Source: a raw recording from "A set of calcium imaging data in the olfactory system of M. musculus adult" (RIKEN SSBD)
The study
The collection uses in vivo two-photon GCaMP imaging of sensory neurons, their axon terminals in glomeruli, and mitral/tufted cells, to compare activity during nasal airflow and during odors at several dilutions.

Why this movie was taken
It is one of many odor trials, not selected for its content. A living, tracheotomized adult mouse is artificially sniffed, one cycle per 0.6 s (inferred). GCaMP3 reports calcium in mitral/tufted cells (dendrites in glomeruli, inferred). The odor is "Hex" (hexanoic acid or hexanal), 1:100, for 12 s; onset at about 55 s is inferred, not recorded. Both panels show the same 453 x 24 µm strip. Top: fluorescence in gray. Bottom: dF/F against the mean of 48-53 s; black no change, red +30%, yellow +80%, white +150% or more, blue -25%, cyan -50%. There are 272 frames, 0.103 s apart, each the mean of 3 scans, covering 48.0-75.8 s of an 81 s recording. Motion and bleaching are uncorrected, detector offset is not subtracted, and dF/F is blurred by 4 µm. No sniff trace is included.

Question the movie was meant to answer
Does calcium in different parts of the strip change around the odor exposure, and if so where, when and in which direction?

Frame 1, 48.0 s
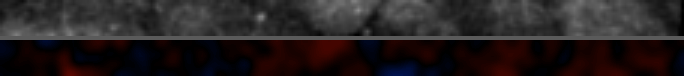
The strip probably crosses a row of glomeruli on the surface of the olfactory bulb, the rounded knots of neuropil where sensory axons meet mitral and tufted cell dendrites. GCaMP3 makes the larger rounded patches stand out, with a dim cleft between the two clearest ones, as expected for dendritic tufts packed into neighbouring glomeruli. A compact bright spot elsewhere could be a cell body or a thick dendrite.

In the mouse, sensory neurons expressing the same odorant receptor converge on one or a few glomeruli and release glutamate onto these tufts, so each glomerulus largely reports one receptor's input. Periglomerular and short-axon cells add inhibition within and between glomeruli, so an odor can raise calcium in some tufts and lower it in others. Airflow alone can also drive activity, because some sensory neurons respond to mechanical stimulation. The trial will test which tufts the "Hex" odor excites, suppresses or leaves alone.

For now the tufts are at rest, about 7 s before the inferred onset. Calcium departs only weakly from baseline, in a patchwork of small rises and falls that does not neatly follow the glomeruli. Sniff-locked or spontaneous activity could contribute, but noise and slight tissue motion explain a single frame equally well.

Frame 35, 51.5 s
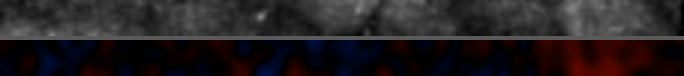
Before the inferred odor onset, mitral/tufted tufts in two glomeruli already follow a weak rhythm at the artificial-sniff rate. In one large putative glomerulus, beyond the cleft-separated pair from the compact bright spot, GCaMP3 signal peaks every 0.6 s from 48.5 s onward. The rise at 51.5 s, about 7% averaged over the patch and lasting about 0.3 s, is its largest pulse so far; the others reach only 0-5%. The tapered member of the pair, nearer the bright spot, swings by a similar few percent, while the remaining territories vary by only about 1%.

The rhythm probably comes from inhaled air acting on mechanosensitive sensory neurons, or from trace odor in that air. In other studies, airflow activates about half of the glomeruli, each to a different degree [PMC13116878], which fits two responsive glomeruli among unresponsive neighbours. Sniff-linked tissue motion explains this less well, because it should also disturb the other glomeruli and the small bright spot, which stay nearly steady. This small airflow-paced fluctuation sets the floor that any odor response must exceed.

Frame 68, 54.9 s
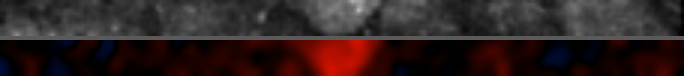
Mitral/tufted tufts in one glomerulus are now strongly excited. It is the member of the cleft-separated pair nearer the compact bright spot. Their GCaMP3 signal is within about 3% of baseline through 54.8 s and reaches about 20-25% above it at 54.9 s, a jump within about 0.1 s. The rise fills the tapered glomerular outline and drops sharply at the cleft, while the neighbour across it hardly changes. This fits receptor-specific input: sensory axons probably release glutamate, depolarizing the tufts and admitting calcium through NMDA receptors and voltage-gated channels. The stable outline argues against tissue motion.

The step is already more than twice the largest sniff-paced pulse seen earlier in this glomerulus, so the first odor-laden inhalation is the likely cause, although onset is only inferred until the rise persists or repeats.

The large glomerulus keeps its weak sniff rhythm, swinging between about -5% and +4% at 53.0-54.3 s. Its brief dips are troughs of that rhythm and need not mean inhibition.

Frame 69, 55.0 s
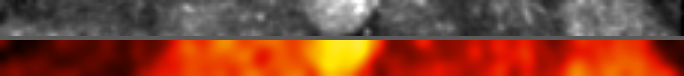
Excitation has spread from one glomerulus to several, each to a different degree. Within about 0.1 s, tufts in the tapered glomerulus go from roughly 20-25% to about 80% above baseline by GCaMP3. Tufts in the broad territory around and beyond the compact bright spot, and in the large glomerulus active at 51.5 s, jump from near baseline to about 40%. The stretch between the cleft and the large glomerulus rises to only about 20-30%, and the far end past the bright spot to about 10%.

This graded pattern, well above the earlier sniff-paced fluctuations, strengthens the odor explanation. Stray light would raise dim areas proportionally most, and the stable outlines argue against motion. Receptors probably differ in affinity for "Hex", and a 1:100 dilution may engage several. The tapered glomerulus leads by about a frame and is the most active so far; in other studies, stronger input also arrives earlier. Weaker rises may be modest input or out-of-focus signal. No suppression is visible yet.

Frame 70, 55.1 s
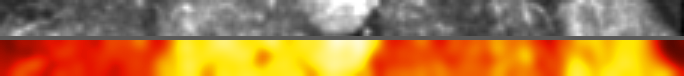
The odor-driven excitation is still building, and tufts along almost the whole strip now take part. Over about 0.1 s, GCaMP3 signal climbs from about 80% to about 120% over baseline in the tapered glomerulus, to roughly 85-90% in the broad territory and to about 75-80% in the large glomerulus. The far end, barely active a frame ago, reaches about 30%.

Sharp steps at the cleft and at the border with the far end suggest separate glomerular inputs. The dim outer edge beyond the large glomerulus stays low, further evidence against stray light. The far end's late rise could be weak receptor input, lateral excitation or out-of-focus fluorescence; because GCaMP3 lags calcium, a one-frame delay cannot decide.

The compact bright spot inside the broad territory rises in step with its surroundings but only to about 60%. It is perhaps a cell body or thick process whose high resting fluorescence makes the same calcium-dependent gain a smaller fraction. Inhibition may already be recruited, but no region falls below baseline.

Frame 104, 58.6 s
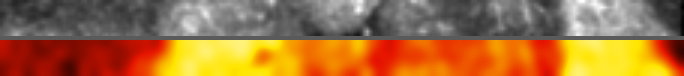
Odor-driven excitation peaks over the first two inhalations, after which every inhalation renews a smaller pulse. At its height, GCaMP3 signal reaches about 140% above baseline in the tapered glomerulus at 55.2 s. By 55.7 s it is about 140% in the broad territory, at or beyond 150% in places, and about 125% in the large glomerulus. The neighbour across the cleft (about 100%) and the far end (about 55%) peak last, at 55.8-55.9 s. All these territories then rise and fall every 0.6 s: the large glomerulus slightly first, the tapered and broad ones together, the cleft's far neighbour about 0.1 s later and the far end last. This repeating order is expected if each sniff delivers odor to inputs of different latency.

Averaged over a sniff, the responses also adapt, from about 120% to 70% in the tapered glomerulus, 125% to 95% in the broad territory and 100% to 85% in the large one. The 58.6 s frame lies near a trough for most of them. The far end falls to about 25% but still pulses, while a thin process there, perhaps a dendrite, fades.

Sensory-neuron adaptation probably contributes: with 30 s of odor in other mice, glomerular responses fell mainly because the periphery adapted [PMC4585128]. Presynaptic or periglomerular inhibition could add to it. Nothing falls below baseline.

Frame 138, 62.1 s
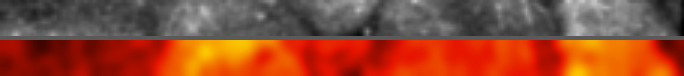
While the inferred odor pulse continues, each inhalation still drives a burst in every glomerulus, on a slowly falling average. Between about 58.3 and 61.8 s, GCaMP3 signal averaged over one sniff falls from about 95% to 70% above baseline in the broad territory, 85% to 60% in the large glomerulus and 70% to 50% in the tapered one. The neighbour across the cleft eases only from about 50% to 45%.

Much larger swings ride on this trend. Around 61.5-62.1 s the broad territory moves between about 50% and 90% and the tapered glomerulus between about 30% and 70% within a single sniff. The 62.1 s frame catches both in their trough while the large glomerulus is already climbing, so the tapered glomerulus matches its neighbour only for that moment.

The slow loss is roughly a quarter of the signal in the three strongest territories and less in the neighbour. Sensory-neuron adaptation or feedback inhibition could do this; uniform bleaching fits poorly with the neighbour's smaller loss. The far end pulses weakly, between about 15% and 25%, and no area falls below baseline.

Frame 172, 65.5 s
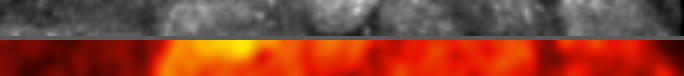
With the inferred odor pulse still on, the glomeruli diverge in how far they adapt, while all keep bursting once per sniff. Between about 61.8 and 65.3 s, GCaMP3 signal averaged over a sniff falls from about 60% to 42% above baseline in the large glomerulus, 70% to 58% in the broad territory and 46% to 30% in the neighbour across the cleft. The tapered glomerulus stays near 52%, and its peaks even recover slightly, to about 75% at 65.3 s. Its early, steep adaptation has therefore reached a steady level, while the other territories continue to lose drive.

Glomerulus-specific differences in receptor adaptation, transmitter release or inhibition probably set these time courses. The large glomerulus often falls while the broad territory is high, but it peaks about 0.1 s earlier in every sniff, so the opposition at 65.5 s is a constant lag and needs no interglomerular inhibition.

The compact bright spot within the broad territory still changes by a smaller percentage than its surroundings, as expected of a brightly labelled cell body or process. The far end pulses weakly around 13%.

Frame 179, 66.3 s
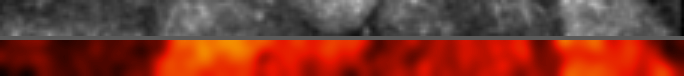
The glomeruli continue to burst once per inhalation, in the same staggered order as since odor onset. Tufts in the large glomerulus fire first: their GCaMP3 signal climbs from about 28% to 55-58% above baseline between 65.5 and 65.8 s, falls to about 24% by 66.2 s, and is rising again at 66.3 s. The broad territory and tapered glomerulus are in their trough at 65.6 s, peak near 65.9-66.0 s at about 70%, and fall again by 66.3 s. The neighbour across the cleft and the far end crest last, at about 66.05 s, the far end by only a few percent.

The 0.6 s period matches the artificial sniff, so each odor-laden inhalation probably renews sensory input, with a latency set by receptor affinity, odor arrival and local inhibition. In other mice, inhalation-linked glutamate pulses onto mitral/tufted tufts likewise start at different latencies in different glomeruli [PMC8059884]. Sniff-linked tissue tilt is less likely, because the pulses are largest where the odor response is strongest, rather than at glomerular edges, and outlines hold steady.

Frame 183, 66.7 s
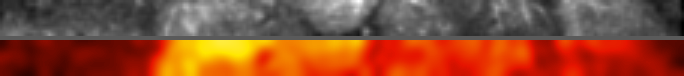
The glomeruli run through another sniff pulse in unchanged order. Tufts in the large glomerulus lead, their GCaMP3 signal peaking at about 50% above baseline at 66.4 s, one sniff after their last peak. The broad territory and tapered glomerulus follow at 66.6 s, both near 70%. The neighbour across the cleft climbs from about 20% to 36%, and the far end to about 13%, both cresting at 66.7 s as the large glomerulus falls back to 26%.

Each inhalation probably delivers fresh odor, and receptor affinity, odor arrival and local inhibition set each glomerulus's delay. The tapered glomerulus returns to almost the same height sniff after sniff, so its terminals still have transmitter to release after more than 11 s of odor.

The large glomerulus halves its response within about 0.3 s. GCaMP3 can follow this: near body temperature calcium leaves it at about 5 per second, a half-time near 0.13 s [PMC4630588]. The fast fall therefore does not require tissue motion. It implies that calcium in these tufts drops quickly between inhalations.

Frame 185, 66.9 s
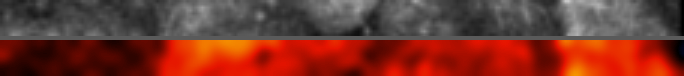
Tufts in most glomeruli enter the trough between pulses while the large glomerulus starts its next one, so the staggered rhythm continues. From 66.7 to 66.9 s, GCaMP3 signal falls from about 65-70% to 35-40% above baseline in the broad territory, from about 55% to 25% in the tapered glomerulus, and from about 36% to 22% in the neighbour. The large glomerulus dips to about 20% at 66.8 s, then jumps to nearly 40% one frame later.

A new inhalation probably reaches the large glomerulus's input first, as in the previous cycles. The troughs of the broad and tapered territories are already slightly deeper than those of the preceding sniffs, which would fit a fading odor supply but is still small. The extreme outer edge also dims toward baseline, but its signal is so faint and variable that it says little about tissue displacement.

The inferred odor offset is near 67 s, so only later cycles can show whether this decline is more than a trough.

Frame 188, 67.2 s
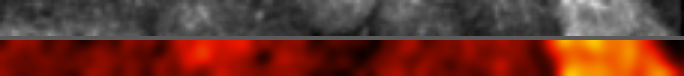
Excitation is collapsing in most glomeruli while the large glomerulus stays active, so the pattern shared since odor onset has broken. Its tufts lead again, with GCaMP3 signal rising from about 40% to 52% above baseline by 67.0 s and holding there through 67.2 s, when earlier pulses would already have been falling. In the previous cycles the broad and tapered territories followed within about 0.2 s. This time neither rises: the broad territory falls to about 20-25% and the tapered glomerulus to about 8%, its lowest since the response began. The neighbour across the cleft eases to about 16%.

The likely cause is odor withdrawal near the inferred 67 s offset, with calcium and GCaMP3 decaying as sensory input stops. The large glomerulus may still sense residual odor or be released from inhibition; airflow alone moved it by only a few percent before the odor.

The far end also departs from the collapse, rising from about 8% to 14%. One more inhalation may have reached its late-responding input with enough odor, or its weak signal may follow fluctuating out-of-focus fluorescence.

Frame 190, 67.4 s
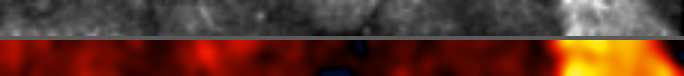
Tufts in the large glomerulus become more excited as the rest of the strip quiets, so their activity after the inferred odor offset is now a rise rather than a plateau. Their GCaMP3 signal climbs from about 53% to 67% above baseline on average, and to about 80% in its most active parts, without the trough that separated its earlier pulses. Slow indicator decay cannot produce a rise, so calcium is probably still entering.

Airflow alone looks insufficient, since it moved this glomerulus by less than 10% before the odor. Residual odor at a preferred, lower concentration, or release from inhibition as its neighbours fall silent, fits better. In other work, some mitral/tufted cells respond selectively when odor concentration drops [PMC6397952].

Elsewhere, the broad territory fades to about 15-20% and the cleft's far neighbour to about 10%, consistent with lost sensory input. The far end's small rise crests near 67.3 s at about 16% and begins to fade. The tapered glomerulus is within about 5% of baseline; the small below-baseline patches lie at its dim margins, too little to show suppression.

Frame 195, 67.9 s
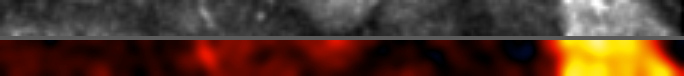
Tufts in the tapered glomerulus fire again after the inferred odor offset, so its input has not simply ended. Their GCaMP3 signal stays near baseline through 67.5 s, climbs to about 25% by 67.7 s, higher in its core, then starts to fade. This comes about 1.1 s after its last peak, roughly two sniff cycles, as if one inhalation failed to drive it and the next succeeded. Residual odor, airflow or rebound from inhibition could explain that. The brightening stays within the glomerular outline while the neighbour across the cleft remains near baseline, which argues against motion.

The large glomerulus reaches about 80% by 67.6 s, dips only to about 73% at 67.8 s and is climbing again at 67.9 s. Its tufts probably still receive a pulse per inhalation, riding on a more sustained input that nearly fills the troughs.

The far end fades to about 6%. The broad territory holds near 12-20%, with a thin oblique process, probably a dendrite, staying near 30%. Calcium may therefore clear more slowly in that process, or it may still be driven.

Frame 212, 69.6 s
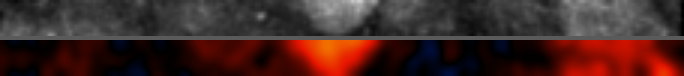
Tufts in the tapered glomerulus recover a sniff-paced rhythm while the large glomerulus passes the peak of its after-response and loses most of it. In the tapered glomerulus, GCaMP3 signal peaks at about 37% above baseline at 68.4 s, 45% at 69.0 s and nearly 50% at 69.5 s, falling to about 15-20% between peaks. The 0.6 s spacing fits one burst per inhalation. The larger later pulses suggest recovery from adaptation or inhibition, with drive from residual odor or airflow. Airflow alone is less likely, since the pulses here before the odor were only a few percent.

The large glomerulus first climbs to about 90% at 68.1 s, then falls to about 20%, in steps interrupted by rebounds at 68.7 and 69.3 s, again 0.6 s apart, so weakening inhalation-driven inputs probably ride on calcium and indicator decay. It now peaks about 0.2-0.3 s before the tapered glomerulus, against about 0.1 s during odor, so their swings look opposed. A change in sniff-phase timing explains this more simply than mutual inhibition. The neighbour across the cleft stays near baseline, with scattered dips too weak to establish suppression. The broad territory and its thin process fade to about 10%.

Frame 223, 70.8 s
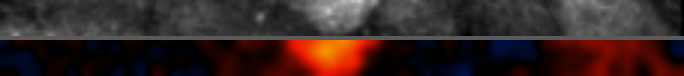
Tufts in the tapered glomerulus keep firing once per sniff, without weakening, almost 4 s after the inferred odor offset. Their GCaMP3 signal peaks at about 50% above baseline at 70.2 s and just over 50% at 70.8 s, with troughs near 20% at 69.9 and 70.5 s, so the 0.6 s pacing continues. Simple washout of odor should shrink successive pulses. Residual odor slowly leaving the nasal mucosa could still sustain them if this glomerulus's receptor is sensitive, or if recovery from adaptation or inhibition offsets the falling dose.

The large glomerulus rises weakly to about 27% at 70.0 s and 22% at 70.6 s and drops to about 12% at 70.3 and 70.8 s, keeping its lead of about 0.2 s. Inhalation therefore still drives it, through input that shrinks with each sniff. A different sniff phase accounts for the opposed swings, and such falls are within GCaMP3's speed, so tissue tilt is not needed. The broad territory returns close to baseline, suggesting its input has ended. Scattered dips elsewhere, including the far end at 70.6 s, do not persist enough to establish suppression.

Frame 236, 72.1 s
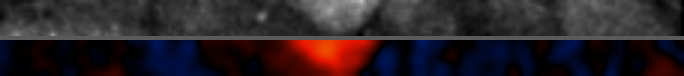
Only the tapered glomerulus stays clearly excited about 5 s after the inferred odor offset, while the large glomerulus finally falls silent. The tapered glomerulus's tufts still fire once per sniff: GCaMP3 signal falls to about 20% above baseline at 71.1 s, returns to about 50% at 71.4 s, dips again at 71.7 s and recovers to nearly 50% by 72.0 s. The pulses have stopped growing, so lingering odor or airflow probably supplies a roughly steady drive.

The large glomerulus manages two more weak pulses, to about 13% at 71.2 s and 6% at 71.7 s, then sinks to near baseline by 71.9-72.1 s, as expected when its odor-driven input ends. Its silence brings no obvious boost in the tapered glomerulus, which weakens the mutual-inhibition idea in favour of different sniff phases.

The neighbour across the cleft and the stretch beyond now sit about 2-4% below their pre-odor level. Lateral inhibition or lost spontaneous activity could cause this. Uniform bleaching fits less well, because the far end stays at baseline, but slow drift of the imaged plane remains possible.

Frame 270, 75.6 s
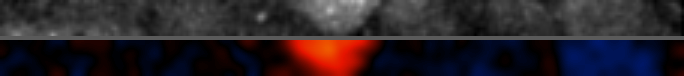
Tufts in the large glomerulus slip below their pre-odor level, while those in the tapered glomerulus keep bursting with each sniff more than 8 s after the inferred offset. In the large glomerulus, GCaMP3 signal goes from near baseline at 72.1-73.2 s to about 5% below it by 74.5 s and about 8% below it by 75.6 s, across most of the territory. This is the trial's clearest glomerulus-shaped decrease, and it lies below the troughs of the weak sniff rhythm seen there before the odor. Uniform bleaching should not single it out, so inhibition, reduced sensory input or an after-hyperpolarization is possible. Slow axial drift could contribute: the compact bright spot dims around 73-74.7 s, although it has largely recovered by 75 s while the decrease deepens.

The tapered glomerulus pulses every 0.6 s throughout, its peaks easing from about 47% to 38% above baseline and its troughs lying near 10-20%. Indicator decay alone cannot sustain repeated rises. Lingering odor that is slowly clearing fits the gentle decline, with airflow as the possible carrier of the rhythm. The broad territory and far end stay near baseline, consistent with their odor-driven input having ended.

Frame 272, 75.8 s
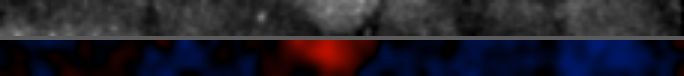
Tufts in the tapered glomerulus are coming down from another sniff-paced burst. Their GCaMP3 signal drops from about 38% to 18% above baseline in 0.2 s, across most of the glomerular outline and to the usual depth of its troughs. Halving this quickly is within GCaMP3's reach near body temperature [PMC4630588], so the fall fits calcium clearing between inhalations and needs no tissue displacement. Because the preceding peaks came at 75.0 and 75.6 s, the once-per-sniff drive evidently persists to the end, from lingering odor or airflow.

The large glomerulus stays about 8% below its pre-odor level throughout. If the tapered glomerulus were suppressing it moment by moment, it might begin to recover here; slower inhibition, lost spontaneous activity or drift remains possible. The neighbour across the cleft and the stretch beyond also sit about 3-4% below baseline, while the far end does not, so these weak decreases are not simply bleaching of the whole strip.

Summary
Sensory axons carrying the same odorant receptor converge on a glomerulus and excite mitral/tufted dendrites there, while local inhibition and adaptation shape the response. GCaMP3 reports the resulting calcium in those tufts. Before the inferred odor onset, the tapered and large glomeruli already followed the 0.6 s artificial sniff, by about 4%, probably because of airflow. At 54.9 s the tapered glomerulus became active, and within about 0.2 s most of the strip joined it. Responses peaked at 55.2-55.9 s, near 140% above baseline in the tapered and broad territories and 55% in the far end. From then on every territory pulsed once per sniff in a fixed order, the large glomerulus first and the far end last, while the average adapted at glomerulus-specific rates. Near the inferred offset at 67 s, most excitation collapsed. The large glomerulus instead rose to about 90% by 68.1 s, then fell, still in sniff-paced steps, to near baseline by 72 s. The tapered glomerulus nearly reached baseline, resumed its pulses from 67.7 s and was still bursting at 75.8 s.

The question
The movie answers most of it. Where and when are clear: calcium rises across nearly the whole strip within about 0.2 s of 54.9 s, most in the broad territory, tapered glomerulus and large glomerulus, least in the far end (54.9-55.1 and 55.2-58.6 s). Most regions fall after about 67 s, but two glomeruli outlast the inferred pulse (67.4-75.8 s). The direction is overwhelmingly upward. The late decrease of about 8% in the large glomerulus (75.6-75.8 s) is small, and focal drift could contribute, so it is not secure suppression. In three other trials of this field with the same odor, the adaptation, the after-responses of the large and tapered glomeruli and the late decrease of the large one all recur, so they are not accidents of this trial. Odor timing is inferred and there is no sniff trace or clean-air trial, so airflow and odor can be separated only by the weak rhythm before onset.

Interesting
1. The tapered glomerulus nearly loses its response at 67.4 s, then resumes pulses 0.6 s apart that grow until about 70.8 s and fade slowly. Lingering odor, with recovery from adaptation or inhibition, could explain this. The pulses are certain and recur in the other trials, though one of these shows them weaker; the cause is not known. Test with a measured odor and sniff trace, clean-air trials, and axon-terminal imaging.

2. The large glomerulus rises as its neighbours fall near 67 s, so its activity is not merely indicator lag. It may prefer a lower concentration or be released from inhibition. Confidence in the rise is high, since all four trials show it, but low in either mechanism. Test with a dilution series and local blockade of GABA receptors.

3. The glomeruli keep a fixed order within each sniff, and in the two that follow airflow alone the peak comes about 0.1 s earlier in the cycle during odor than before it. Odor could thus be encoded as a shift of sniff phase as well as a change in size. Confidence is moderate: the pulses track response strength rather than tissue edges, which makes motion unlikely, but without a sniff trace the phase is only relative. Test by sniff-triggered averaging across odors, concentrations and sniff rates, with motion tracked in a calcium-insensitive fluorophore.

